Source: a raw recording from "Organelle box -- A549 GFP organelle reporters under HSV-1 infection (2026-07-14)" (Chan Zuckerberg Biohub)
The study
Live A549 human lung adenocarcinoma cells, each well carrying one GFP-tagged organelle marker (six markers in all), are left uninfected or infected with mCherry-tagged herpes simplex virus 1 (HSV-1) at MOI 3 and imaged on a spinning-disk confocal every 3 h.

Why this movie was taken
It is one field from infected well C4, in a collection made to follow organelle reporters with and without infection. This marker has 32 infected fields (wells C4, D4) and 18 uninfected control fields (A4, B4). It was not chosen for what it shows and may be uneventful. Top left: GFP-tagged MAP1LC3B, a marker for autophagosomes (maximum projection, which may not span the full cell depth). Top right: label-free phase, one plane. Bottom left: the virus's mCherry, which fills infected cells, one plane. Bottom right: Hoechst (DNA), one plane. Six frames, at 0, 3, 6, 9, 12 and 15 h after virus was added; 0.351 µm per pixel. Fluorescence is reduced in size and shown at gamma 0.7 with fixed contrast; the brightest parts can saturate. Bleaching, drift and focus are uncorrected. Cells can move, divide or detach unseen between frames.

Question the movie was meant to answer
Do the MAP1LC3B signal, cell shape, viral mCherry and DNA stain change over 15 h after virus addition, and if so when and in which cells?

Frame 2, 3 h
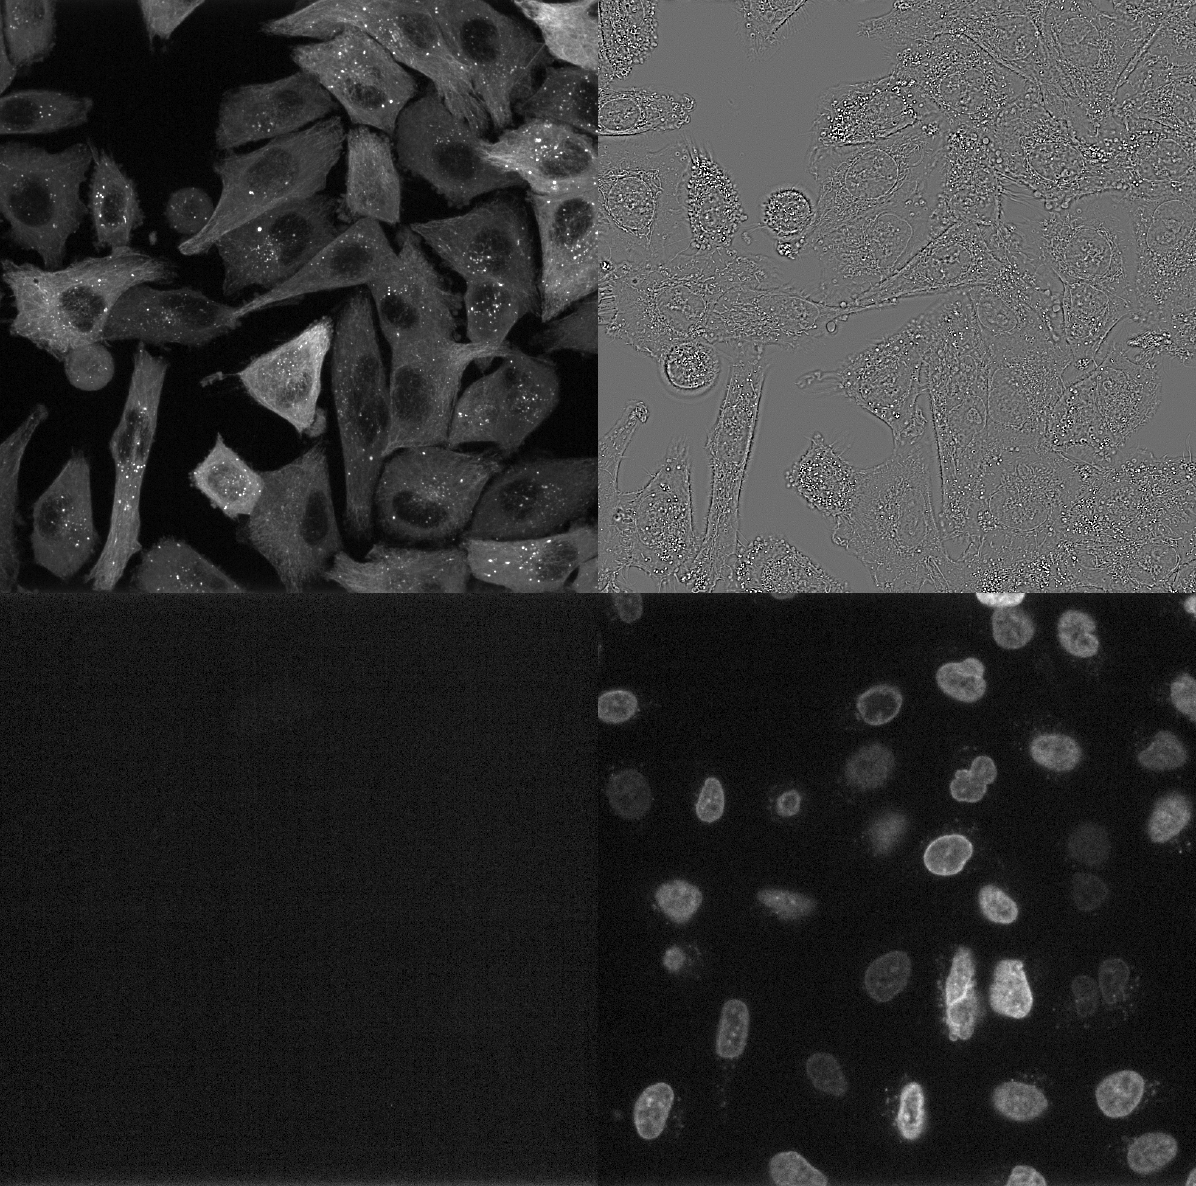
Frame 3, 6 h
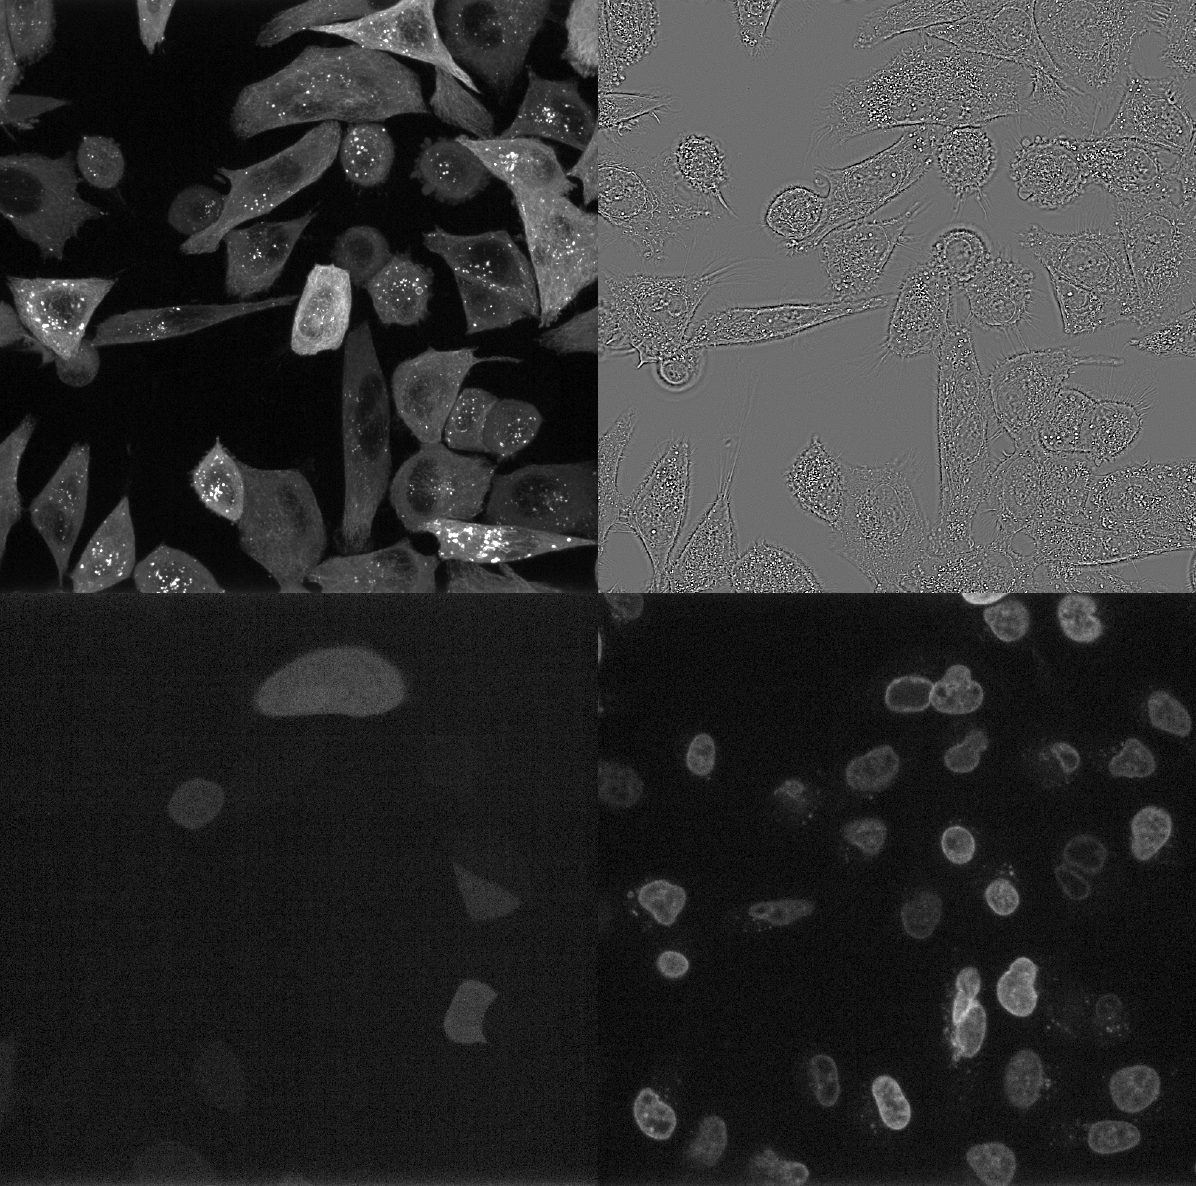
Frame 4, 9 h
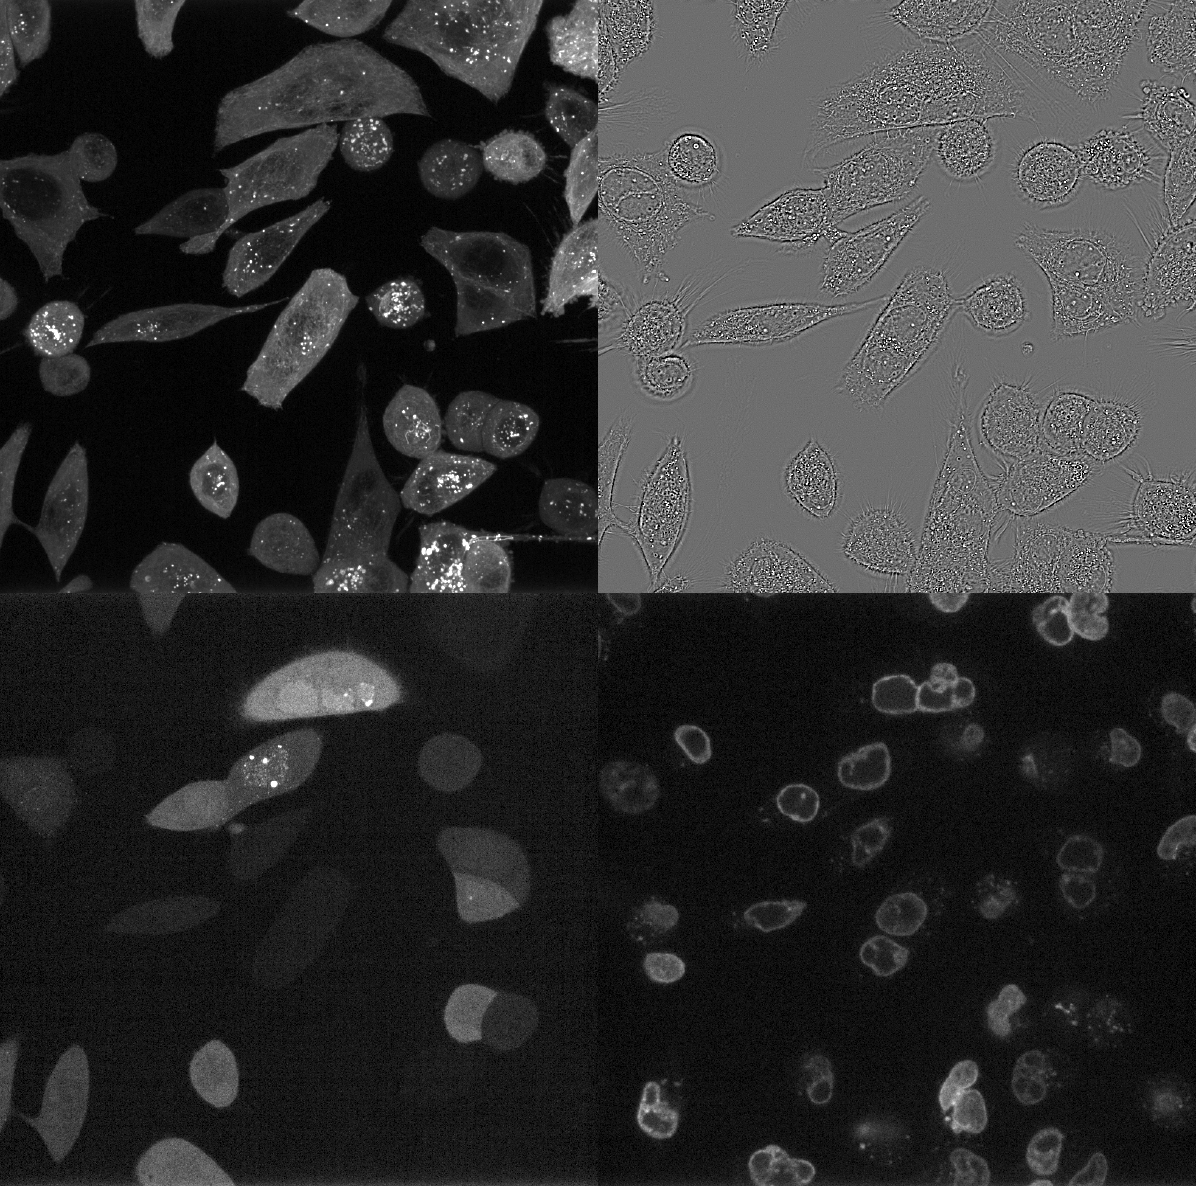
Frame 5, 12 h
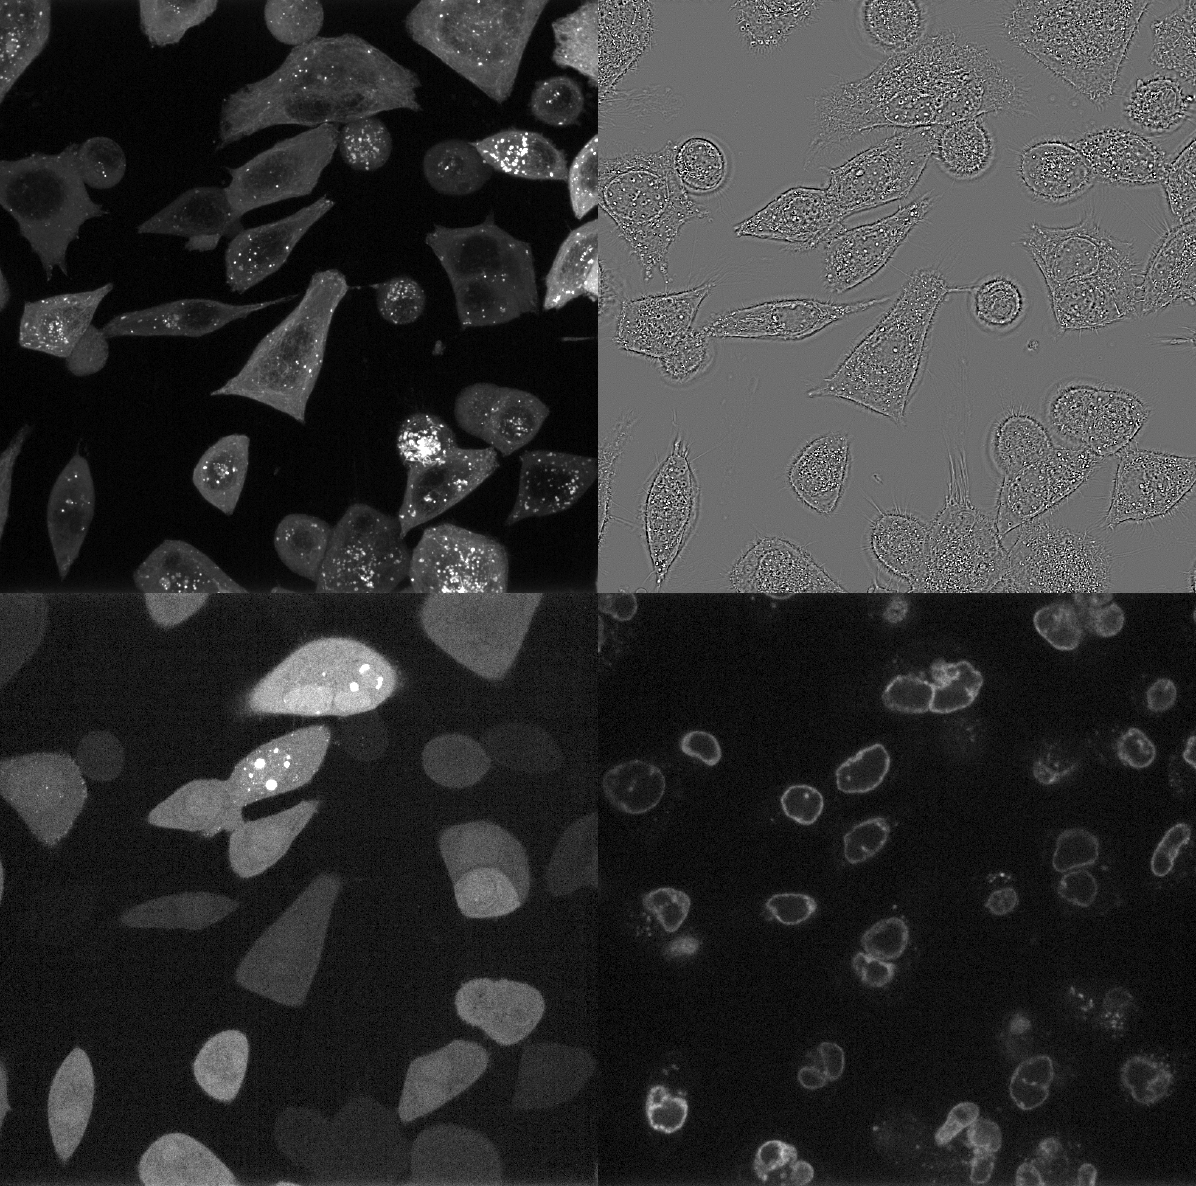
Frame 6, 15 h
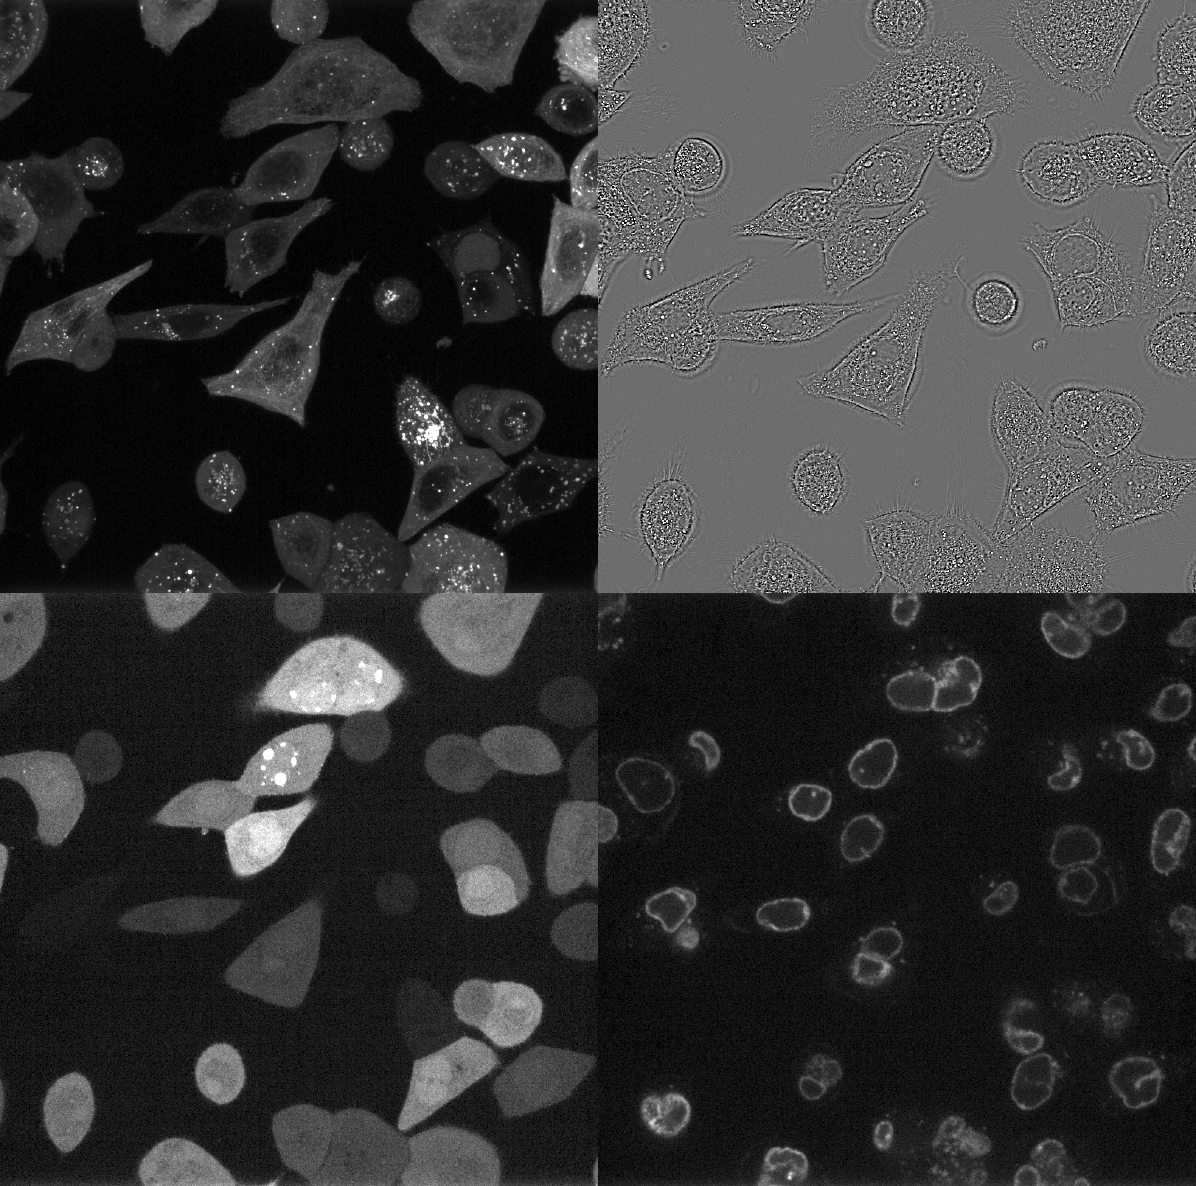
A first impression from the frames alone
LC3B reverses its distribution: nucleus lights up while the cytosolic haze falls. Seen: the nucleus is dark for LC3B at 12 h. By 15 h a disc matching the Hoechst outline is brighter than the surrounding cytosol, puncta remain outside it, and the cell still holds its mCherry. The earlier note measured about fourfold nuclear gain and more than half of the cytosolic haze lost. Known: LC3 can shuttle through the nucleus, and a nuclear acetylated pool is described in other systems. Inference: soluble LC3B may be imported or trapped, or may leak in through a nuclear envelope altered late in infection, while cytosolic LC3B is lipidated or degraded. Nothing in the background predicts this, and other strongly positive cells do not show it clearly, so it may be a brief or rare late state.

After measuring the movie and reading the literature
Autophagy marker floods some nuclei late in herpes infection
Late in herpes infection, 3 cells in the 4 infected fields examined switched an autophagy marker from mostly outside the nucleus to brighter inside it within one 3-hour step, and the cause is untested.

The cause could not be tested: these movies hold no import or permeability reporter, z-stack, free-GFP control or short interval. What can be shown is the event and how often it was found.

In healthy A549 cells the LC3B reporter fills the cytosol and leaves the nucleus dark. The cell named by the first reader does so until 12 h, then inverts: by 15 h nuclear LC3B has risen about fourfold (26 to 106), cytosol has fallen by about half (68 to 38), and N/C goes from 0.39 to 2.8 (3.3). The disc ends at the Hoechst rim (median offset 0.2 px) and projected GFP falls only 12%. mCherry bleed is ruled out by its dark, mCherry-richer neighbour. So the observation is right for this cell.

Counting widely, 3 cells show it: this one and one in each of 2 of 3 other infected movies, set against 63 mCherry-positive nuclei in four last frames (not a blind count). In two uninfected movies, 1 of 263 tracked pairs was a hit, and it was mitotic. It is thus uncommon, and restriction to infection rests on two control fields.

The projection could produce a false version: in rounded cells, cytosol above the nucleus inflates N/C, which explains most automatic hits. It explains the target poorly, because the cell stays spread, cytosol dims, and the bright area follows the Hoechst rim; but without z-sections material over the nucleus is not fully excluded. mCherry is a single plane, so its N/C (1.2-1.3) is only a rough reference.

Both repeats have paired nuclei that differ. In C_4_3 one reaches N/C 2.84 and the other 1.05, from 0.47 and 0.34; mCherry shows no step between them. In D_4_4 one goes 0.38 to 1.68 while the other stays 0.61 to 0.69. This favours nucleus-by-nucleus barrier change, and dilated pores are known at 12-16 h (PMC6584977). Against it, the dim C_4_3 nucleus also loses exclusion, so different timing of a cell-wide change is possible, and D_4_4's excess over mCherry (1.29) is small. Other touching pairs stay dark. I give barrier change plus retention 45%, import control 20%, cytosolic release 20%, free GFP 10%. The first reader's own list of causes is left undecided.

No paper comes with the data. The nearest I opened, PMC12294389, saw no nuclear GFP-LC3 at 6 h in HSV-1 infected HOG cells; nuclear retention of GFP-LC3 without virus is known (PMC2843706). What remains new is the late, abrupt switch in a few infected cells.

The archive's GFP stacks of these three cells would settle the projection question; a nuclear-import reporter imaged every few minutes from 12 h would test the barrier.

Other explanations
1. Regulated import, nuclear acetylated pool or blocked export, about 20%. For: enrichment above mCherry in 2 of 3 cells; both C_4_3 nuclei rise; leptomycin raises nuclear LC3 in trabecular cells (PMC13622259). Against: D_4_4 left nucleus does not rise; PMC2843706 reports nuclear enrichment maintained independently of active export.

2. Cytosolic release, with microtubule loss (ICP0, PMC2882321) freeing LC3B to equilibrate and bind in the nucleus, about 20%. For: filamentous haze early. Against: unequal nuclei. May combine with the best explanation.

3. Free GFP cleaved from LC3B, about 10%. For: D_4_4's 1.68 is not far above mCherry. Against: 2.8 in the other two, and the target nucleus ends brighter than its cytosol was at 9 and 12 h. Untested.

4. Projection or focus artefact, under 5% for the target, somewhat higher for the repeats. See the full report.

5. Permeabilised dying cell, under 5%: mCherry retained. C_4_3's cell does retract at 18 h.

6. mCherry bleed, excluded. Mitosis, excluded for the three (Hoechst rim), and seen in one control.

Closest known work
Nearest, PMC12294389 (passages opened): HSV-1 in HOG cells; nuclear LC3B staining is a polyclonal-antibody artefact, transfected GFP-LC3 gave no nuclear signal at 6 hpi (MOI 40), LC3B absent from nuclear fractions. Same virus and GFP-LC3 reporter; differs in cell, early fixed time point and opposite result. What is left as new: a late (15-18 h), live, abrupt nuclear switch of GFP-LC3B in a few cells, with unequal neighbouring nuclei.

PMC2843706 (passages opened): EGFP-LC3 in uninfected COS-7 is about 1.8-fold nuclear, slow to cross the envelope, proposed held in large complexes; EGFP is equal. Nuclear retention of GFP-LC3 is therefore not new; the infection switch is.

PMC6584977 (passages opened): HSV-1 dilates nuclear pores, shown at 12-16 hpi in Vero cells by EM. Same timing, no LC3 or live reporter.

PMC13622259 (preprint, passages opened): stretch and leptomycin raise nuclear LC3. No virus.

PMC2882321 (passages opened): ICP0 dismantles microtubules. No LC3.

PMC6401484, PMC3416809 (abstracts only): LC3 or autophagy in HSV-1, no nuclear switch mentioned.

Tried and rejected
- N/C over all nuclei: high values in infected fields come mostly from rounded cells. Not used as a frequency.
- Spread cells with a sudden even rise: 11 infected hits in 212 tracked pairs, 1 in 263 uninfected. On viewing most infected hits are rounding or rotating cells; the target is the clear one, and the filter missed both repeats, which were found by eye. The true rate is therefore unknown, and the zero of two control fields was judged by the same filter plus viewing 4 of 7 frames of each.
- Radial Hoechst masks failed for D_4_4; hand circles used. D_4_4 N/C depends on the cytosol region: 1.68 with a ring, about 1.9-2.5 with three chosen spots.
- Similar but rounded, weak or edge cells not counted: C_4_3 near (305,222) and (400,375), D_4_4 near (545,375).
- Only 5 of 9 other movies could be opened.

